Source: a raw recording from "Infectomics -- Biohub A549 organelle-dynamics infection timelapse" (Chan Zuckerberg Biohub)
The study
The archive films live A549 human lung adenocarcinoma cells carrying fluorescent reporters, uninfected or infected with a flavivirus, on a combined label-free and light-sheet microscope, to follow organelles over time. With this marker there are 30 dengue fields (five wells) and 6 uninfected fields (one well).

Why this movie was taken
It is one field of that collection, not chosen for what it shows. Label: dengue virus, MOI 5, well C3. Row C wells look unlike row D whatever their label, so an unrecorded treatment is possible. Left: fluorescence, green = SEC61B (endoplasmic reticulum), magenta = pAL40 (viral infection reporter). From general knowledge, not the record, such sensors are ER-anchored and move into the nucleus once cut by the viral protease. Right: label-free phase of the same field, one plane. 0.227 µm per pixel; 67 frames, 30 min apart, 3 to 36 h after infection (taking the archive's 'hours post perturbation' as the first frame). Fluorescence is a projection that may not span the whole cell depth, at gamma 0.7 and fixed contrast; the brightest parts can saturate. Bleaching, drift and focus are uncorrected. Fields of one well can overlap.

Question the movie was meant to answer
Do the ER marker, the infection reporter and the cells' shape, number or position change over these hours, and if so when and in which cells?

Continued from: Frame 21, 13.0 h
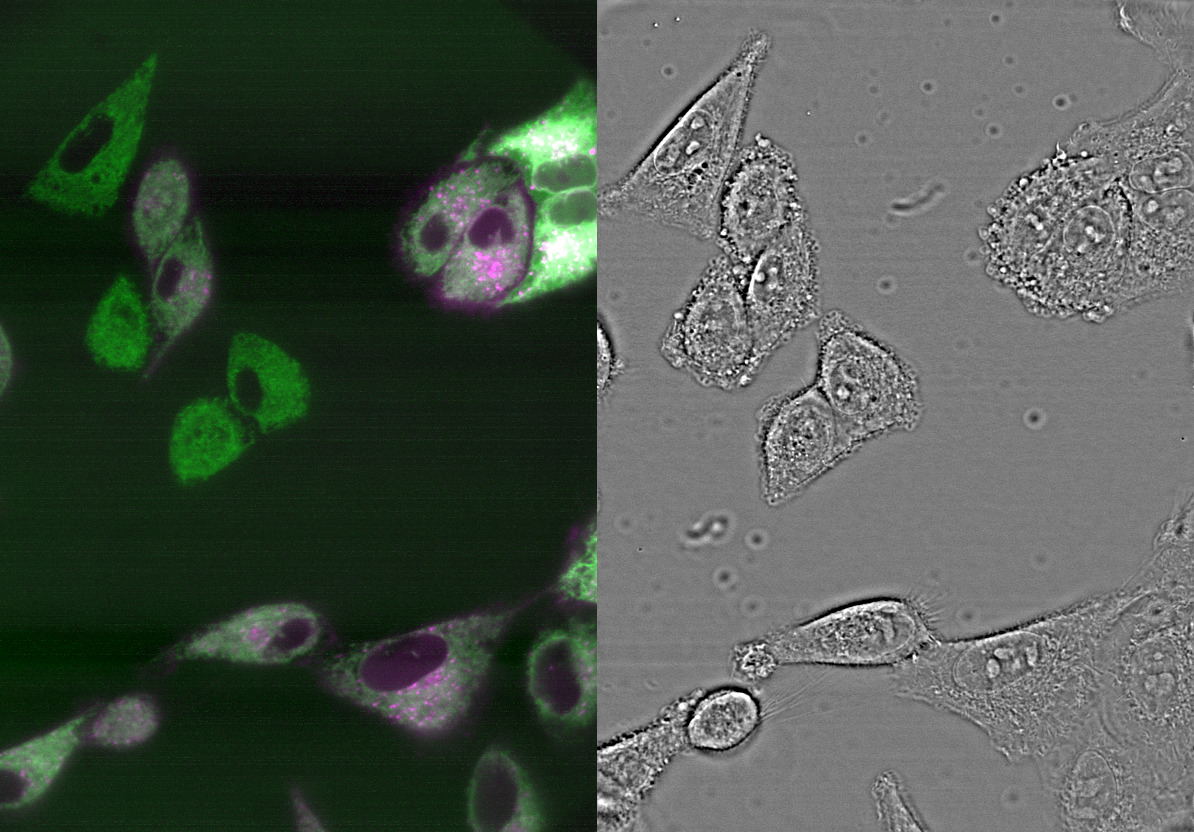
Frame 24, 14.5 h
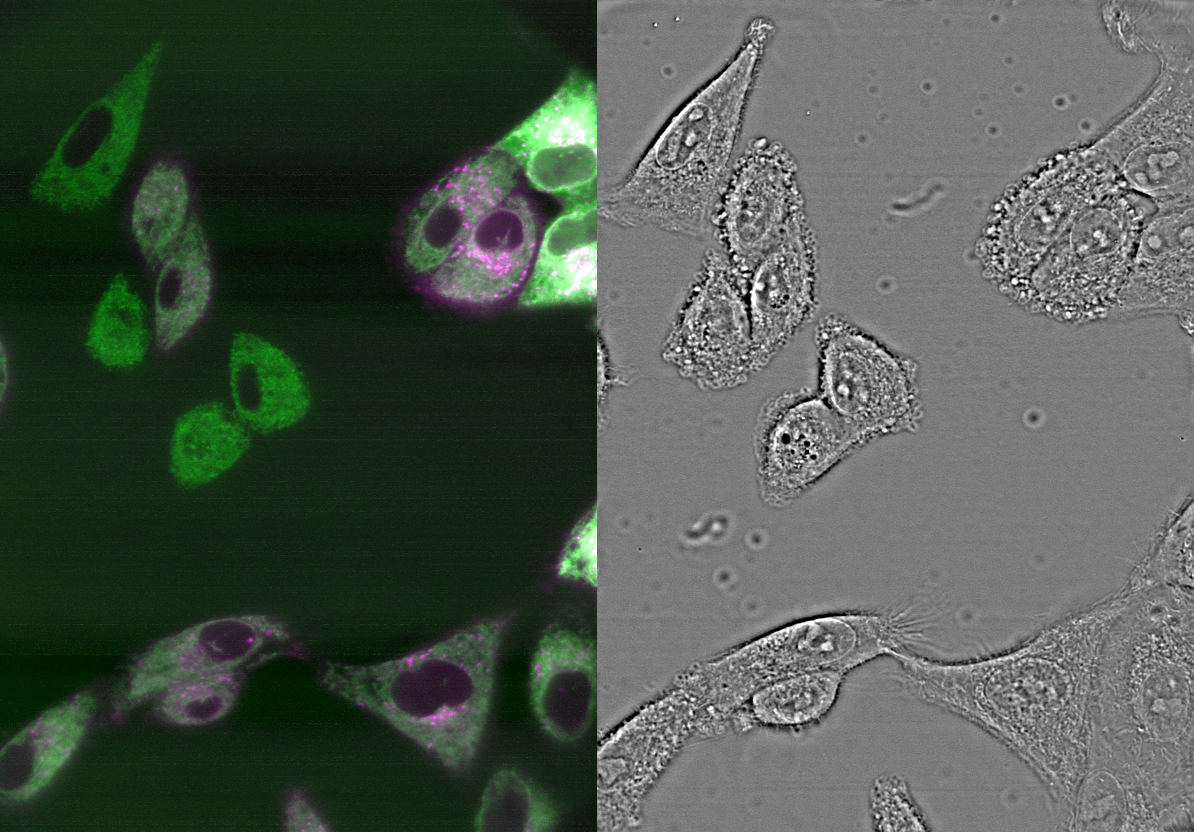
The compact neighbour's rounding at 13.0 h is again reversible: it spreads into a spindle by 13.5 h, extends a membrane tip by 14.0 h, then shortens and tucks beneath the spindle cell by 14.5 h. Repeated adhesion and contraction, rather than division or death, best explains this. The spindle cell lengthens beside it, and a narrow strand now links it to the migrating cell.

Vacuolation continues in the lower SEC61B-only cell. The phase-dark bodies present against its nucleus since 5.5 h now lie over the nuclear region as the cell compacts, and they become more distinct by 14.5 h, when small gaps perforate its SEC61B signal. These are probably fluid-filled vacuoles, such as swollen endosomes or macropinosomes, since dense nucleoli look bright in this phase image. They could reflect stress, but similar bodies occur in an uninfected well of this row, so they are not evidence of infection.

In the compact pair, pAL40 puncta disperse from a juxtanuclear clump, as mobile vesicles would. Where nuclei are clear, pAL40 stays brighter in the cytoplasm, so cleavage remains undetected.

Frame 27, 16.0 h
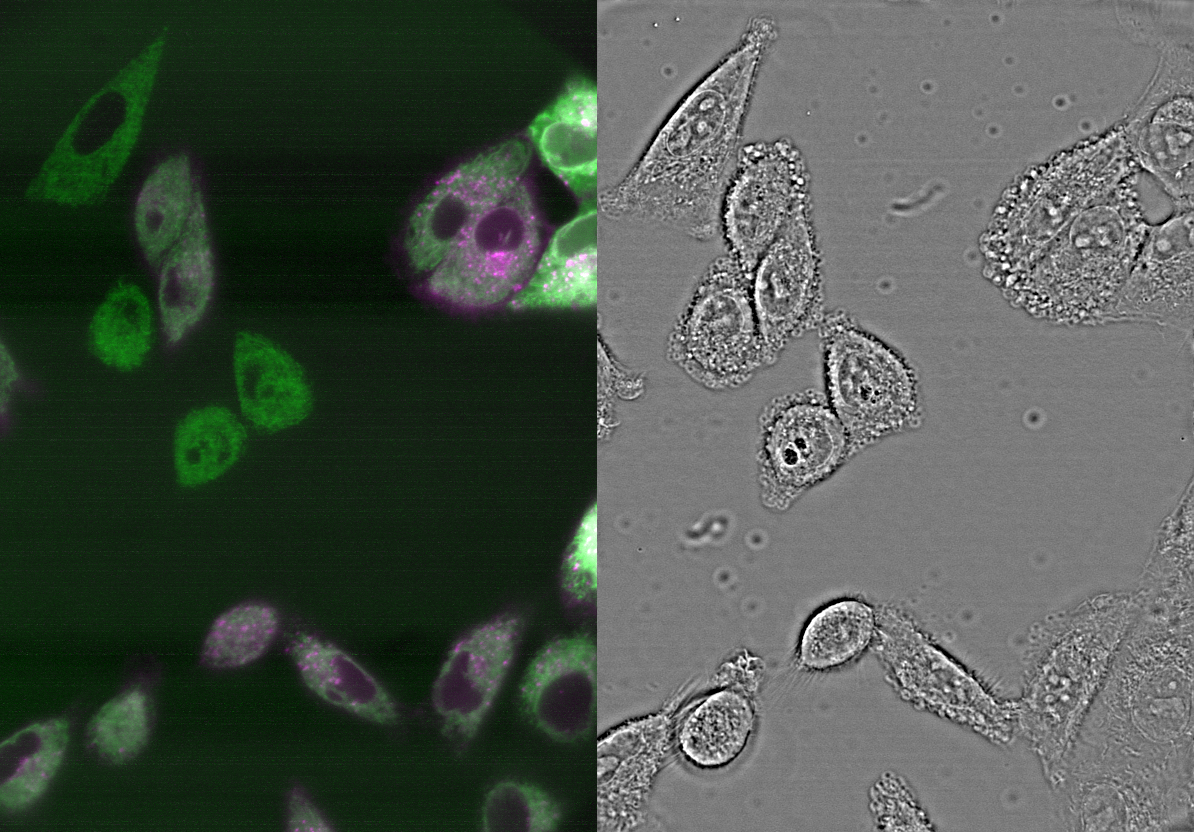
The migrating cell has most likely divided, so another reporter-expressing cell can complete mitosis here. Still spread with an ER-ringed nucleus at 14.5 h, it is rounded by 15.0 h on radiating retraction fibres, with no smooth nuclear space. By 15.5 h two flattening cells occupy its place, both with pAL40 puncta and clear nuclei. Those nuclei remain dimmer in pAL40 than their cytoplasm, so cleavage is still undetected.

Mitotic rounding probably broke the strand to the spindle cell. The spindle cell and its compact neighbour contract by 15.0 h, then separate; the neighbour extends a pAL40-bearing, SEC61B-poor tip and touches one daughter by 16.0 h. The spindle cell stays rounded, which alone does not show mitosis or death.

In the lower SEC61B-only cell, many small vacuoles give way to fewer, larger ones that exclude SEC61B, suggesting fusion or swelling. Its partner now shows similar bodies, so vacuolation is no longer confined to one cell, though its cause remains unclear.

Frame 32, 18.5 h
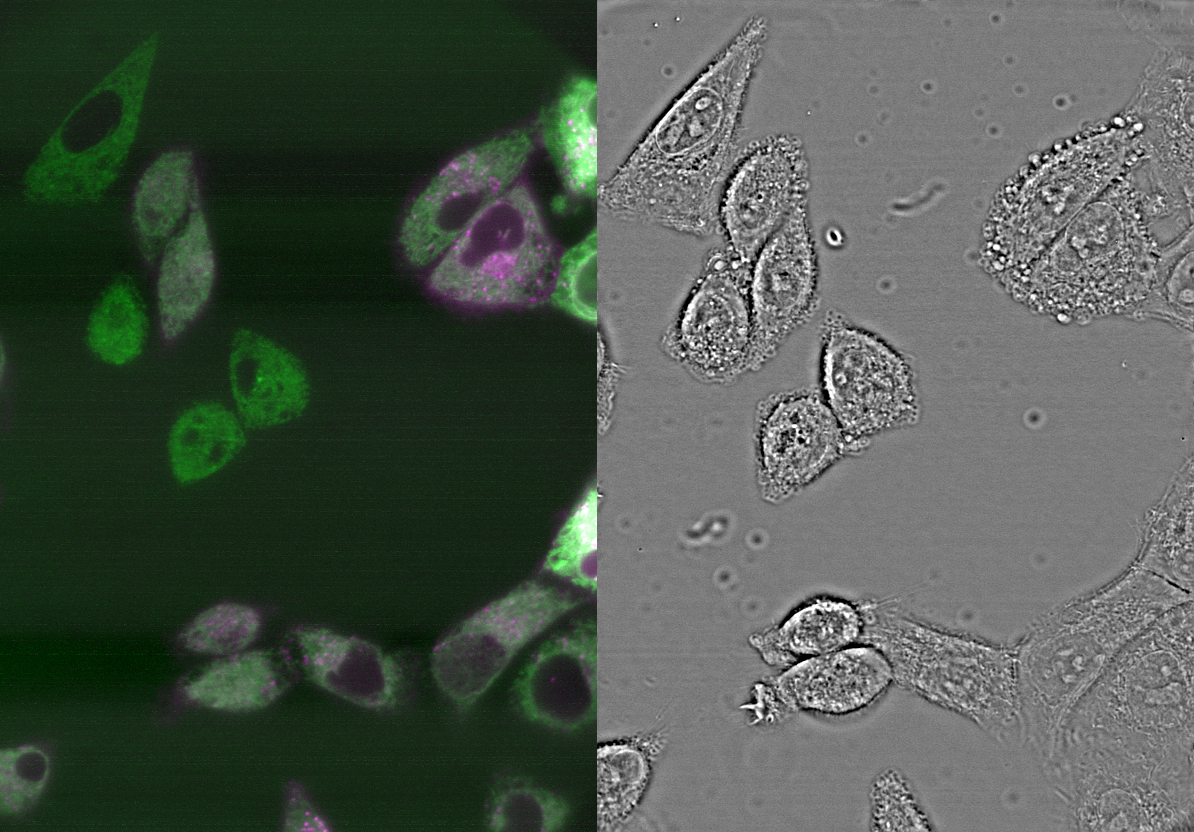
The two compact cells beside the newly divided daughters move together while repeatedly spreading and contracting. One rounds against the nearest daughter at 16.5 h, flattens broadly by 17.5 h, then narrows again by 18.5 h. The other shows a clear nuclear space at 16.5 h, rounds up on retraction fibres by 17.0 h, and by 18.5 h lengthens beneath the first, trailing ragged membrane. No division follows, so adhesion turnover and actomyosin contraction probably drive these shapes.

The farther daughter spreads and meets the strongly expressing cell at the field edge. Its nuclear space hazes over, but pAL40 does not exceed its cytoplasm, so ER overlap is as likely as entry; cleavage remains undetected.

In the lower SEC61B-only pair, the large vacuoles shrink by 17.0 h into smaller, changing ones, and the partner's nucleus is clear again. Vacuolation is therefore at least partly reversible, not steadily progressive. A small SEC61B focus in the partner from 17.5 h may be locally dense ER.

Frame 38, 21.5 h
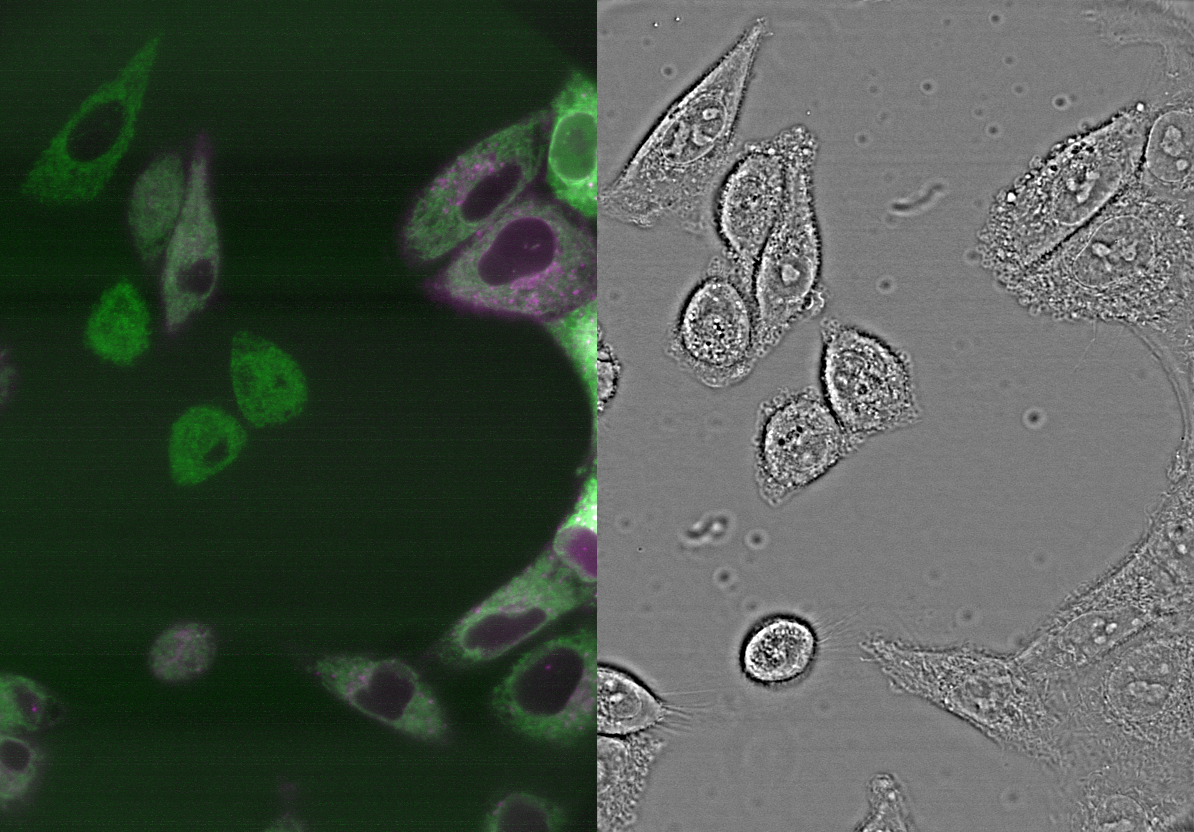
The two compact cells part for good. One stretches away by 19.0 h, rounds up by 19.5 h and crawls to the field edge, where it flattens by 21.5 h trailing retraction fibres. The other stays a spindle tethered to the nearer daughter until 21.0 h, then detaches and rounds within half an hour, losing its clear nuclear space. Sudden tether failure with actomyosin contraction is likeliest, though mitotic entry cannot be excluded.

The farther daughter's nuclear haze clears by 20.5 h, supporting the view that it was overlapping ER rather than pAL40 entry. In the compact pair, the juxtanuclear pAL40 cluster disperses by 20.0 h, again like mobile vesicles. The strongly expressing edge cell that touches the farther daughter brings more of its nucleus into view. Nuclear pAL40 there is the highest in the field, yet only about equal to the cytoplasm beside it and dimmer than its bright juxtanuclear clusters. A soluble or leaked pool in a strong expresser could give this; a cleaved, nuclear-targeted reporter should leave the nucleus brighter. No other nucleus overtakes its cytoplasm.

In the lower SEC61B-only pair, vacuoles come and go, and the ER focus fades by 21.5 h.

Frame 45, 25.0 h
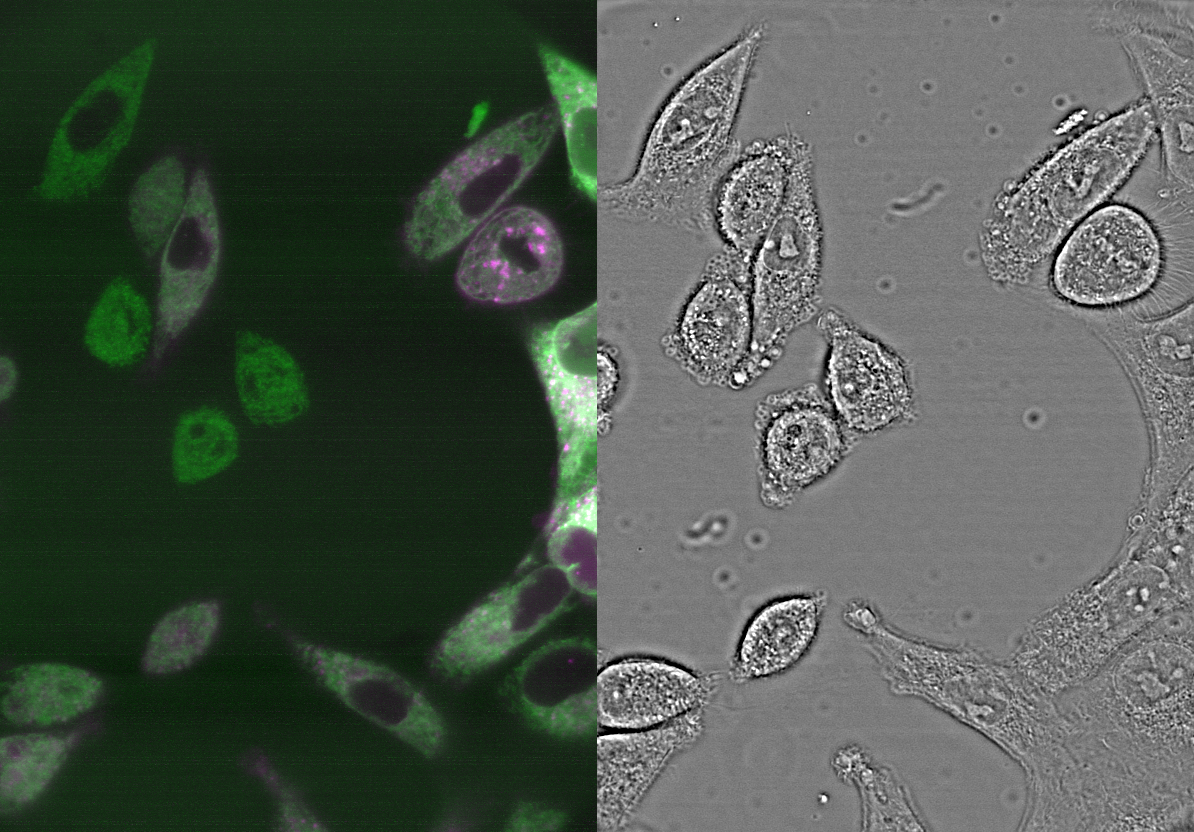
The lower cell of the compact pair is most likely entering mitosis. It stays spread until 24.5 h, but its smooth nuclear space becomes deeply cleft from 24.0 h as pAL40 puncta gather beside and within the cleft. In other cells, the envelope is drawn inward near the centrosomes before it opens, with dynein loaded on the envelope at this stage (PMC10791920), and this may be the same step. By 25.0 h the cell has rounded on radiating retraction fibres, and coarse pAL40 clusters surround an irregular area excluding both markers, probably condensed chromosomes. Division is not yet visible. If the envelope has opened, nuclear pAL40 here cannot report cleavage.

The compact cell that rounded at 21.5 h puts out a tip by 24.0 h and becomes a spindle by 25.0 h without dividing, so its rounding was reversible contraction. It now nearly touches a neighbour spreading in from the field edge. The nearer daughter, left behind when that cell detached, elongates toward it, its thin SEC61B-poor tip carrying pAL40.

Vacuoles persist in the lower SEC61B-only pair. No intact nucleus clearly overtakes its cytoplasm, so cleavage remains undetected; the strongly expressing edge cell stays near parity without rising.

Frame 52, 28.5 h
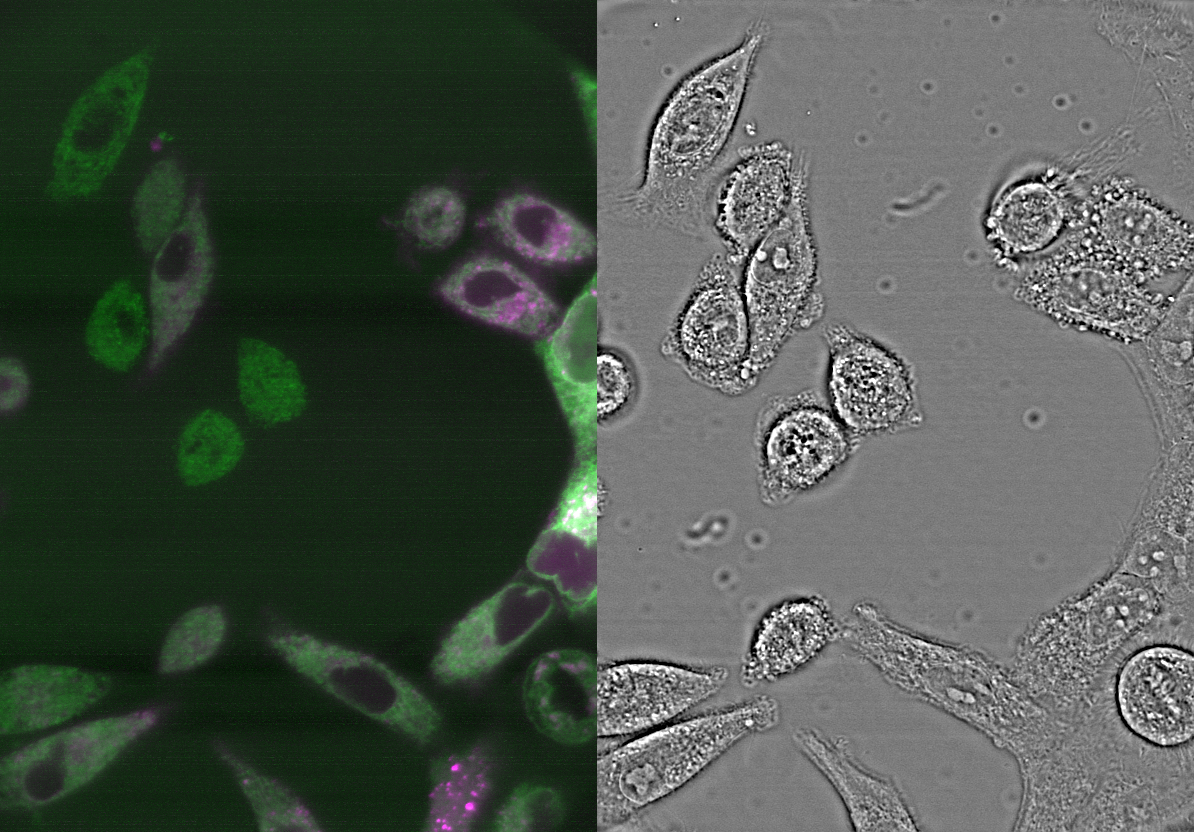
The lower cell of the compact pair completes mitosis, confirming the earlier guess. Two rounded daughters lie side by side at 25.5 h, their pAL40 puncta clustered toward the shared boundary. By 26.0 h each has a clear, ER-ringed nucleus beside a juxtanuclear pAL40 cluster, probably endolysosomes or Golgi regathering near the centrosome. With the envelopes rebuilt, pAL40 remains brighter in the cytoplasm.

The upper cell of that pair now probably enters mitosis too. It narrows and loses its clear nuclear space by 27.0 h, rounds smoothly on retraction fibres by 27.5 h, and at 28.0 h its ER is drawn into curved strands beside a dense mass. By 28.5 h the body in focus is smaller, with marginal blebs. Cortical blebbing is common around cytokinesis, but no second cell is visible yet, so abnormal mitosis or early death remains possible.

The upper of the two probable daughters seen at 3 h, spread since then with a large clear nucleus, rounds abruptly between 28.0 and 28.5 h, its ER patchy around an irregular dark area. It is probably entering its own mitosis, about 25 h after its birth, so its cell cycle has not stalled. A vacuole in the lower SEC61B-only pair enlarges to 26.5–27.5 h, then shrinks. A cell entering below has bright pAL40 puncta, which do not themselves indicate cleavage.

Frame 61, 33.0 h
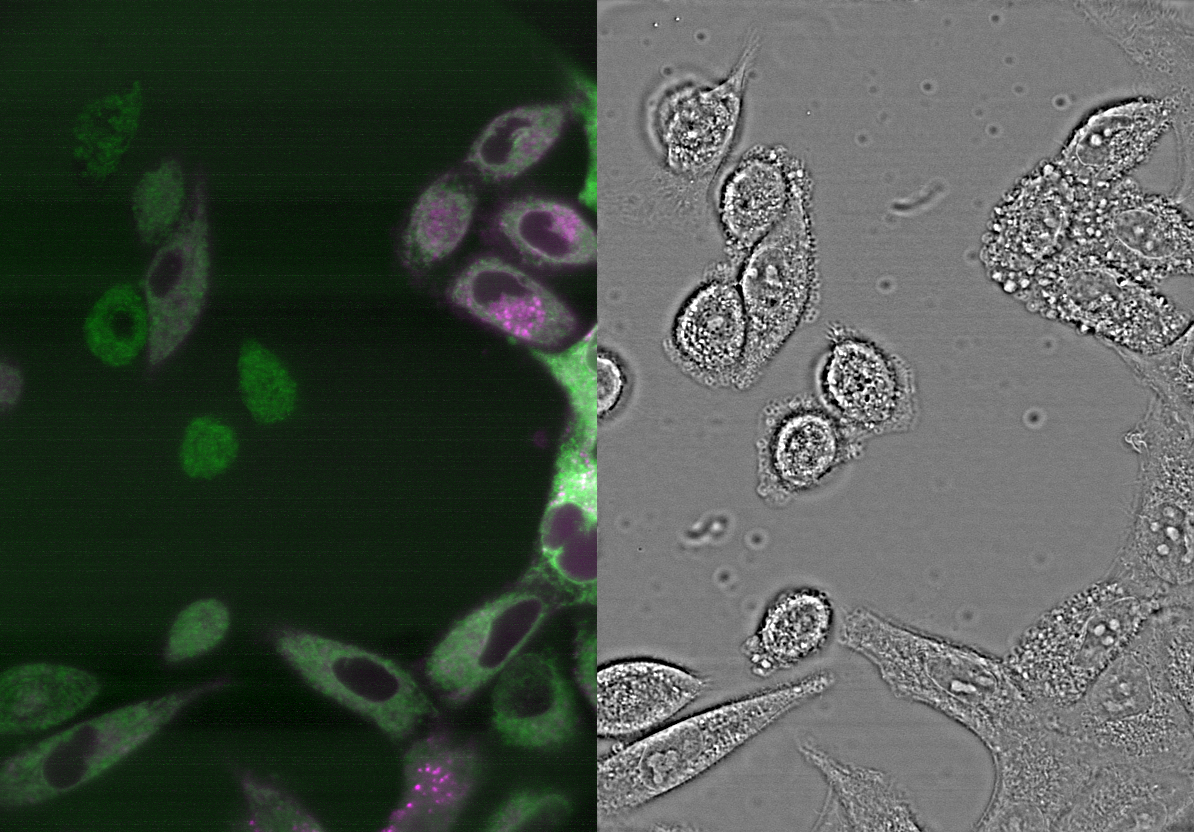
The upper cell of the compact pair divides. Two rounded cells occupy its place at 29.0 h, and both flatten and show nuclear spaces by 30.0 h. In the daughter beside the older pair, pAL40 covers the nuclear region by 33.0 h. Vesicles or ER above the nucleus could explain this as well as nuclear entry, so it is not yet evidence of cleavage; clear nuclei elsewhere stay dimmer than their cytoplasm.

The ER-bright cell that rounded at 28.5 h divides as well. By 29.0 h its ER rings a small nucleus and a sister with its own ER rim borders the field; the nucleus enlarges as the cell flattens. Having itself been one of the probable daughters at 3 h, it has completed a cycle of about 25–26 h.

The upper SEC61B-only cell fails. It gradually shortens and loses its clear nuclear space by 31 h. From about 32 h a smooth, translucent bulge balloons from its side while its tail stays anchored, and by 33.0 h its SEC61B is faint and patchy, several-fold weaker than at 27.5 h, while the lower pair loses only about a quarter. That gap is too large for shared bleaching, so swelling with ER disruption is likely, though the cell may also be lifting out of the sampled depth. The lower SEC61B-only pair remains compact, and its large vacuoles have gone.

